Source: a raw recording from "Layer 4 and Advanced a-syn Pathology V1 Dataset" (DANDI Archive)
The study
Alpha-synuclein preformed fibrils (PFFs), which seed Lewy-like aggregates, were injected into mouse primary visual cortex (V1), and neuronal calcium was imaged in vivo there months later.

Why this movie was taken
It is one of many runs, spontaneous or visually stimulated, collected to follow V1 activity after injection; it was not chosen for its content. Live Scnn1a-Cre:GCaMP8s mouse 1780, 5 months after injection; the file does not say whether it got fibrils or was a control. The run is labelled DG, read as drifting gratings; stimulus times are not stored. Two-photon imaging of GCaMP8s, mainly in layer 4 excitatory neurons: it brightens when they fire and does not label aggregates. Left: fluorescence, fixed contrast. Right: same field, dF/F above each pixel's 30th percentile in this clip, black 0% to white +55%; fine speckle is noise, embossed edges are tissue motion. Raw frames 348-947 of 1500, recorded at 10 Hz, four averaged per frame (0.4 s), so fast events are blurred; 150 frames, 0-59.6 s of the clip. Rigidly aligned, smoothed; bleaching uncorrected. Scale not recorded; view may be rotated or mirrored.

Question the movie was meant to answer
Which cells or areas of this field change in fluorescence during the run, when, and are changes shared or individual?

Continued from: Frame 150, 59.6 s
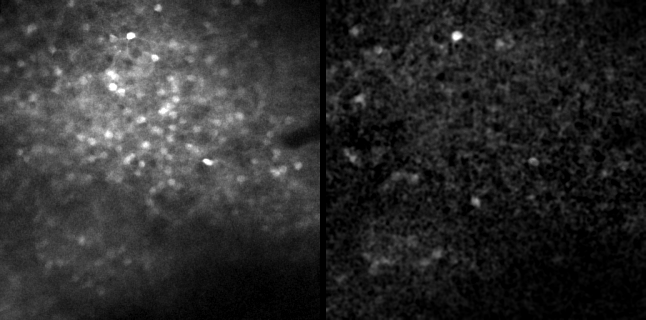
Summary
Layer 4 excitatory neurons of V1 pool thalamic and recurrent input, while inhibition normally keeps their firing sparse. Spikes admit calcium, which brightens GCaMP8s; neuropil reports pooled dendrites, axons and out-of-focus cells. Activity began low (0.0 s), then passed among single neurons and small groups, with local neuropil rises, as on the flank at 12.8 s. One vessel-side neuron dominated: it burst at 2.0-2.4 s, then fired at 9.6-23.2 s, 28.8-36.4 s, 37.6-44.0 s and 45.6-48.0 s, and briefly at 57.2 s. Its long episodes imply repeated spiking. Other cells kept separate timing, including a flank neuron peaking at 45.2-46.0 s and border somata at 37.2-37.6 s and 55.6-59.6 s. The whole field also swung together, from about 15% above baseline (5.2 s) to 8-11% below it (6.8, 26.8-27.6, 33.2 and 52.0 s), with shallower dips such as 23.6, 40.0 and 58.8 s. Because dF/F is black below baseline, these modest dips look like total collapses. Somata kept their pattern and relative contrast through them, so nothing shows a depth shift. Shared neuropil input is a plausible cause; a general brightness change is not excluded.

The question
The movie answers this partly. Individual changes are clear: the dominant neuron is bright in fluorescence and dF/F at 36.0 s, has weakened by 48.0 s and is only weakly active at 59.6 s, when the border neuron is bright instead. Other flank, cluster and sparse-tissue cells have their own times. Some changes are shared locally, as on the flank at 12.8 s, at one edge at 20.4 s, or in the sparse patch at 55.6-58.0 s. Changes across nearly the whole field, such as the rise at 36.0 s and the dip at 27.2 s, are shared by neuropil and somata alike. Neuropil in V1 is known to fluctuate coherently over at least 200 µm [PMC5519560], but without a reference signal these cannot be assigned to input rather than brightness; around 47.6-52.0 s and 58.0-58.8 s tissue movement also confounds them. Without stimulus times or treatment, the movie cannot show what drove firing or whether fibrils altered it.

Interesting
1. The dominant neuron fires in episodes of several seconds, separated by pauses. This could reflect orientation tuning to repeated gratings, intrinsic bursting or raised excitability. I am fairly sure of the episodes, but not of their cause. Aligning traces to stimulus times and comparing spontaneous runs would separate drive from bursting; fibril and control mice, with aggregates stained afterward, would test pathology.

2. Small neuropil patches rise with a few nearby somata (flank at 12.8 s, about 21% against 3% on the vessel side; sparse patch at 55.6 s, about twice the cluster's rise), perhaps marking clustered thalamic or recurrent input. Confidence is moderate. Imaging thalamic axons alongside these cells, with a calcium-independent reference channel, would test it.

3. The whole field brightens and dims together by about 10%, often within a second, and another grating run of this mouse shows swings of similar size. They could be waves of visual or arousal-linked input to the neuropil, or a non-neuronal change in brightness; movement accompanies only some of them. The swings are certain, their cause is a guess. Stimulus times, running and pupil recordings, and a calcium-independent reference channel would separate these.

